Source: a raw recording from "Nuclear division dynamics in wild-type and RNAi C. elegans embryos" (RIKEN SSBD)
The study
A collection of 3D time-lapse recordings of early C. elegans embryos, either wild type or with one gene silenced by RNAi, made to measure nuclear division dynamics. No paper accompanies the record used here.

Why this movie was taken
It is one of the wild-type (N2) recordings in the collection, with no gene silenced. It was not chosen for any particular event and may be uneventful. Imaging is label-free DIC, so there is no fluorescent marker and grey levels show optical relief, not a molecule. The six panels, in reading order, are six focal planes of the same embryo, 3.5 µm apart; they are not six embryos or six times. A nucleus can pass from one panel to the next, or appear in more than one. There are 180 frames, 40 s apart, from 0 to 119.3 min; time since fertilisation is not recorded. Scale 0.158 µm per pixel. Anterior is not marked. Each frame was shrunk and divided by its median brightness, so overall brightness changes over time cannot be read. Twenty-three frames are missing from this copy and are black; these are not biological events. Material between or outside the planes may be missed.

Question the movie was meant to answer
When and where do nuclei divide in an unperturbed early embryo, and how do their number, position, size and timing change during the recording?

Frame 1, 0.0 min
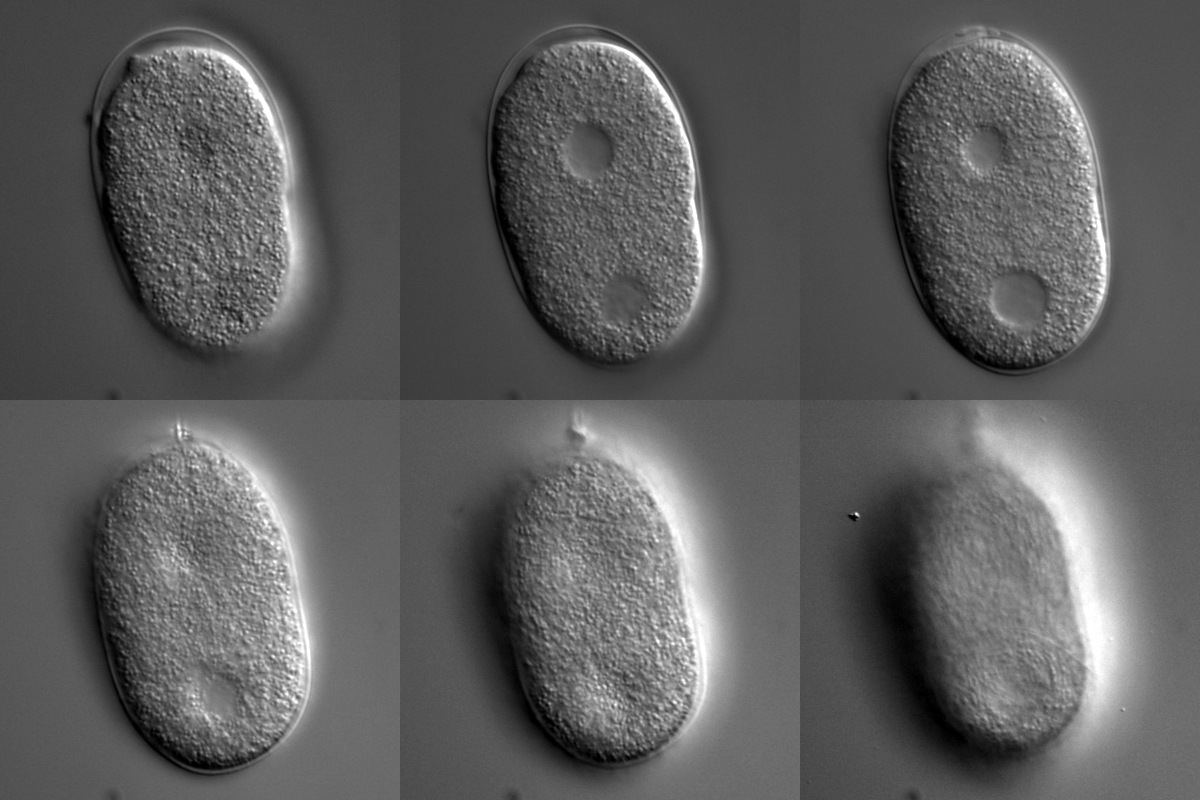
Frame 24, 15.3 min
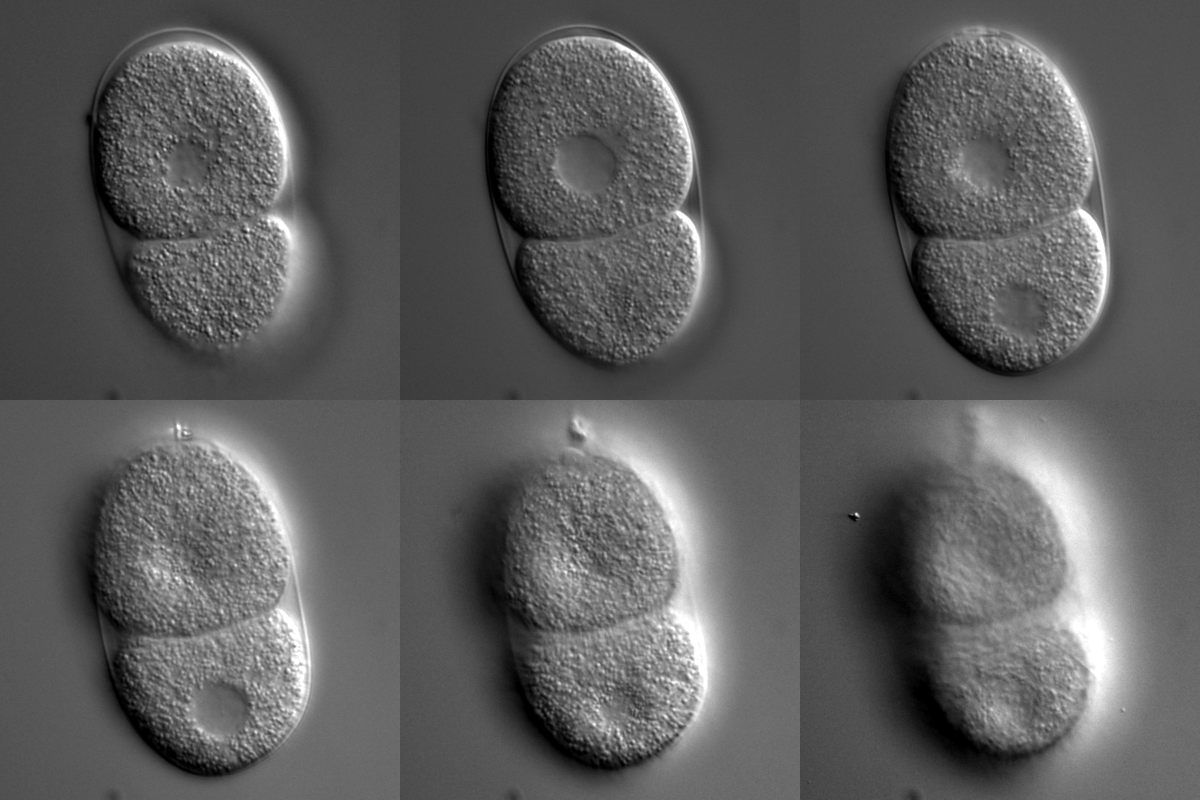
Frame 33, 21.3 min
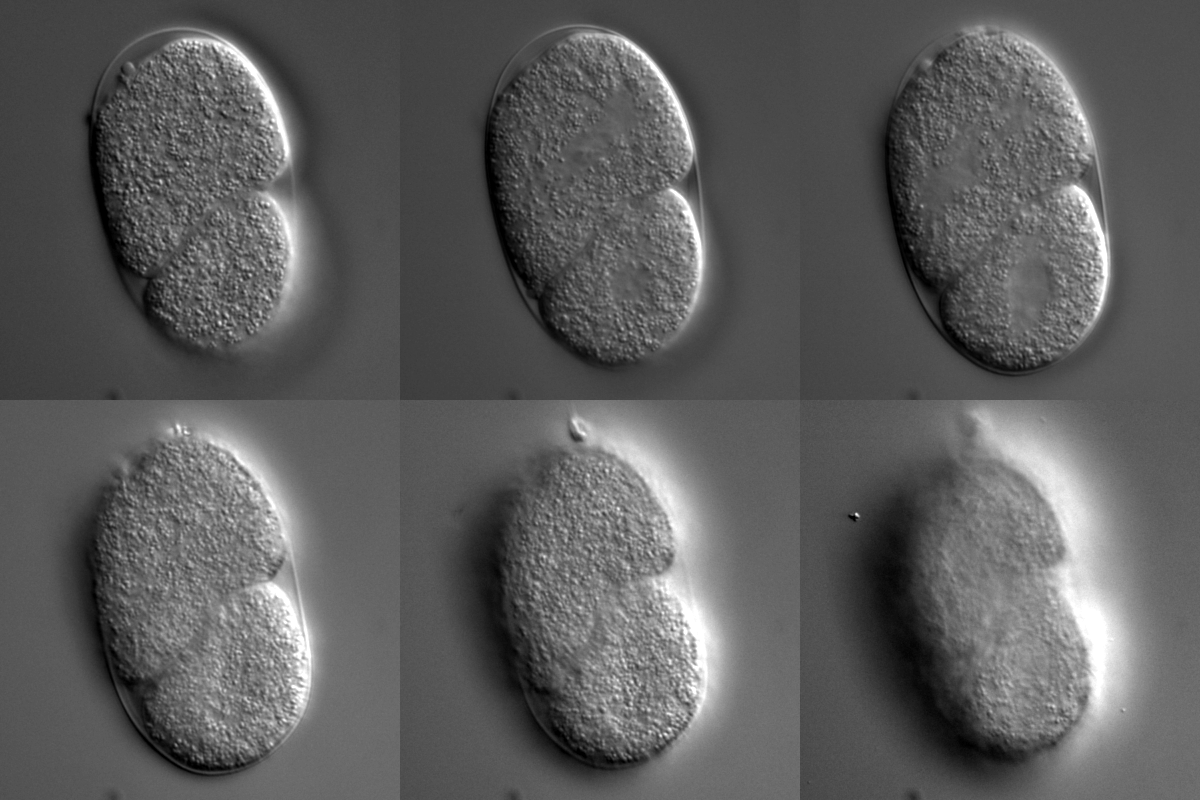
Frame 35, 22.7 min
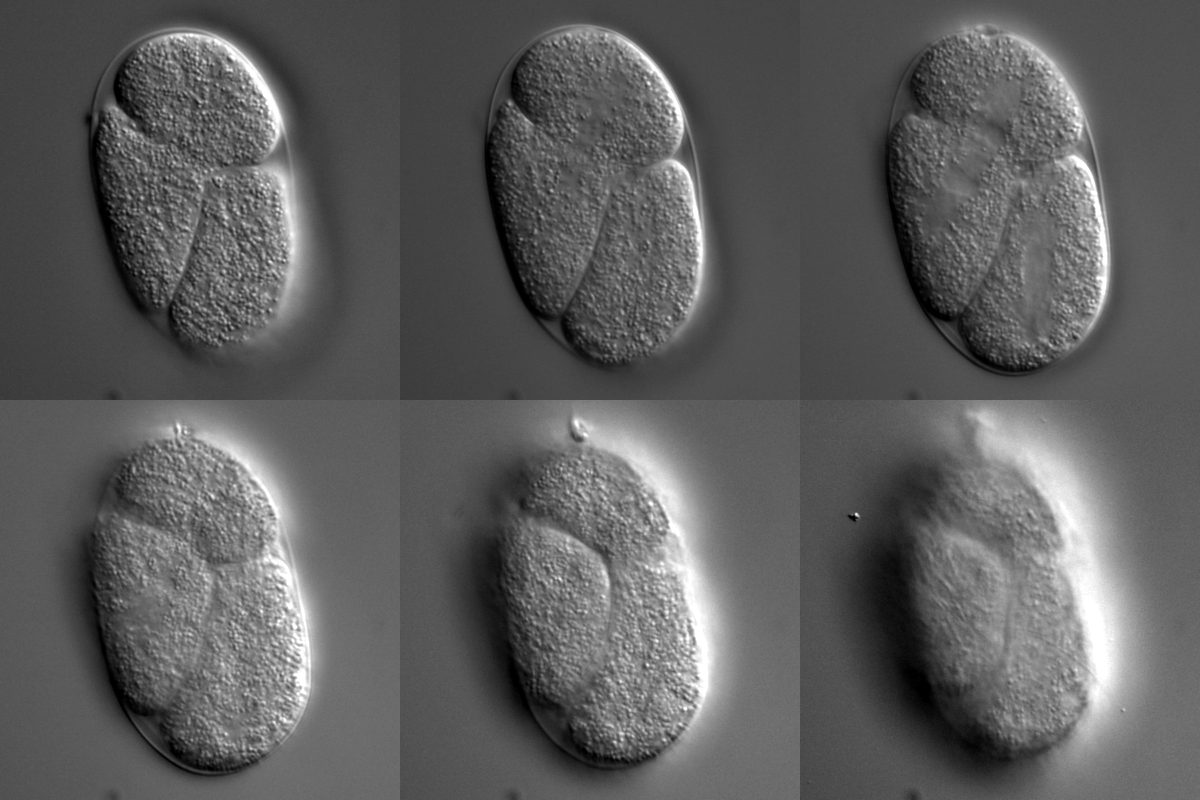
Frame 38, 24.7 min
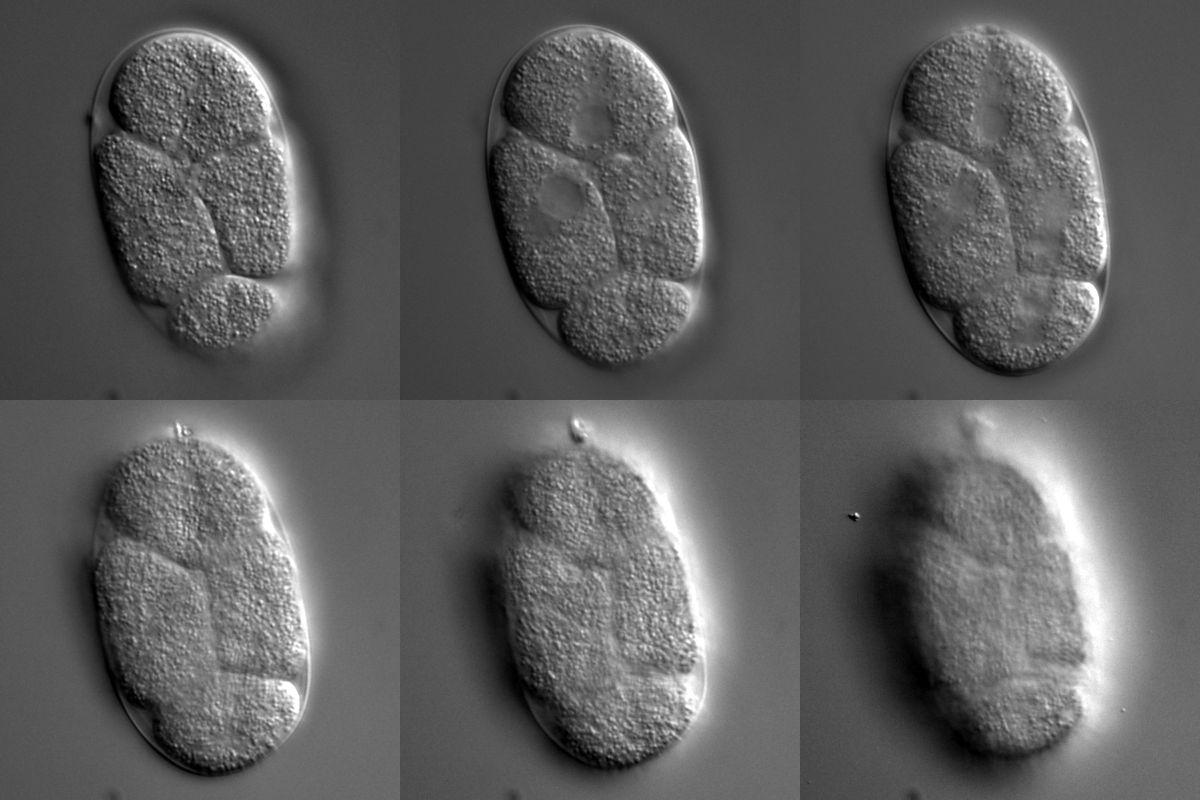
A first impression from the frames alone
The future ventral flank may be marked by surface asymmetry long before AB skews. The zygote's shallow indentation at 0 min, the early cleavage notch near 6.7 min and the wider AB–P1 gap at 10–20 min all appear stronger on the same flank. P1 later slides anteriorly along that flank (21.3–22.7 min) while AB extends posteriorly along the other. Dorsoventral orientation is usually linked to the skew of AB's spindle as it elongates in the shell. A looser gap on one side could bias which way the skew falls, through asymmetric furrowing or local shell geometry. This is one embryo, so a match has a one-in-two chance, and DIC relief makes notches on the bright edge look deeper.

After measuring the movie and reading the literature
Early furrow side does not reliably predict belly
In this worm embryo the first cleavage furrow cuts deeper, and for a few minutes the gap between the two cells is about one micrometre wider, on the side that becomes the belly, but the other five embryos examined do not repeat this consistently.

Tests that came out against the idea, or could not be run, come first. Repeating the gap measurement in five other embryos went against it: at the mid two-cell stage none of five had the wider gap ventrally (three dorsal, two ties; masked reading). A membrane marker, other DIC angles and any perturbation are unavailable, so cause is untested.

The C. elegans dorsoventral axis becomes visible when AB skews in the shell and P1 slides forward along the future ventral flank. Here that is image right. The first reader saw three earlier marks on that flank. The frame 1 indentation exists but is about 1 µm deep, with a left-right difference inside reading error; it is pseudocleavage, and it regresses. The cleavage notch does start on the right, about 1 µm deeper at frame 12, though not in the shallowest plane. The gap is opposite at frame 15, about 1.1 µm wider ventrally at frames 19 and 22, and equal at frames 30-31, just before the skew. So the marks are partly there, but not as one continuous asymmetry.

I oriented each embryo by its own AB division and read depths twice, the second time with labels hidden and panels randomly mirrored and inverted. Masking was imperfect. Furrow onset was ventral in four of six, dorsal in two (p 0.31); unmasked, three, one and two ties. Mid gap was ventral in one of six, this embryo. Late gap was ventral in none of six, two dorsal and four ties (p 0.09). My unmasked reading had given a late ventral lean, three of six and none dorsal; it did not survive. The late readings differ by 5.8 px on average, as large as the effect.

Imaging could produce part of this. Depths average 6 px greater on the DIC-bright flank at onset, and an automatic detector failed its control and mostly marked that flank. Only planes 1-2 were scored, so the leading edge can be missed in z. Frame-wise median scaling should not move edges (inference). DIC is not the whole story: two onset calls fall on dark flanks.

The best account is coincidence of ordinary features. Unilateral zygote furrowing is known; the nearest paper I opened is PMC6983721, with PMC12013513. PMC11194556 reports a randomly oriented AB spindle at metaphase. Singh and Pohl 2014 could not be opened. What remains is a weak lead, furrow side against ventral side, four of six embryos, with the two strongest furrows (4.5 and 2.5 µm) both ventral. The record is silent.

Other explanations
1. DIC shear makes the bright flank look deeper (a contributor, about 50%). For: masked depths average 6.2 px (onset), 3.2 (mid) and 1.7 (late) deeper on the bright flank; in the first reading every ventral call came from an embryo with a bright ventral flank. Against: masked onset in mdh-1 RNAi is ventral on its dark flank, tbx-33 RNAi is deeper on its dark flank, and the furrows of wt_N2_030131_01 and 03 are clearly unilateral by shape.
2. The leading edge of the first furrow truly biases DV polarity (about 7%). For: 4 of 6. Against: 2 of 6 opposite, p 0.31, this embryo's leading edge oblique in z.
3. A looser gap or shell geometry lets P1 slide there, as proposed (about 2-3%). For: this embryo at frames 19-24. Against: 0 of 5 replicates at mid stage, and 0 of 6 late, in the masked reading.
4. Mounting or compression sets both furrow side and skew plane: possible, not testable here.

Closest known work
Nearest opened: PMC6983721 (passages): the first furrow is slightly asymmetric with a central midbody, and the midbody remnant is cited as a polarizing cue in DV axis formation. Same furrow asymmetry; the passages read do not score furrow side against skew direction.
PMC12013513 (passages): unilateral zygote furrow with leading and lagging edges; defining signals incompletely understood. No DV link in the passages read.
PMC11194556 (passages): AB spindle randomly oriented at metaphase, aligned with the long axis in anaphase, then leaves the DV-LR plane in a late rotation. Does not test furrow side in the passages read.
PMC6803361 (passages): compression induces rotational flow and asymmetric midbody position.
PMC6776615 (passages): DV and left-right patterning attributed to rotational flow and contact asymmetries.
PMC6053242 (abstract only): modelled eggshell effect on pseudocleavage.
Not opened: Singh & Pohl 2014, Dev Cell 28:253, seen only as a reference; its title links rotational flow, asymmetric midbody positioning and DV axis formation, and it may already contain the idea.
Left as new: only an unproven furrow-side versus skew-side correlation (4 of 6).

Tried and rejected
Texture segmentation followed the eggshell, not the cell, and was dropped. The automatic gap-area measure missed gaps obvious by eye and mostly marked the bright flank. First hand reading not blind; repeated with labels hidden, order shuffled, and panels randomly mirrored and contrast-inverted. Masking was imperfect: some embryos are recognisable. It removed the late ventral lean and reversed my earlier statement that no ventral call falls on a dark flank. AB-P1 contact tilt as a predictor was rejected by eye: in wt_N2_030131_01 and 03 it opposes the later skew. wt_N2_030213_03 looked dorsal-wide at frames 19-24 (27 vs 16, 26 vs 12 px), tied in the first scoring and was dorsal in the masked one. Not possible here: a membrane marker, mounting at other DIC angles, perturbation, a large sample.

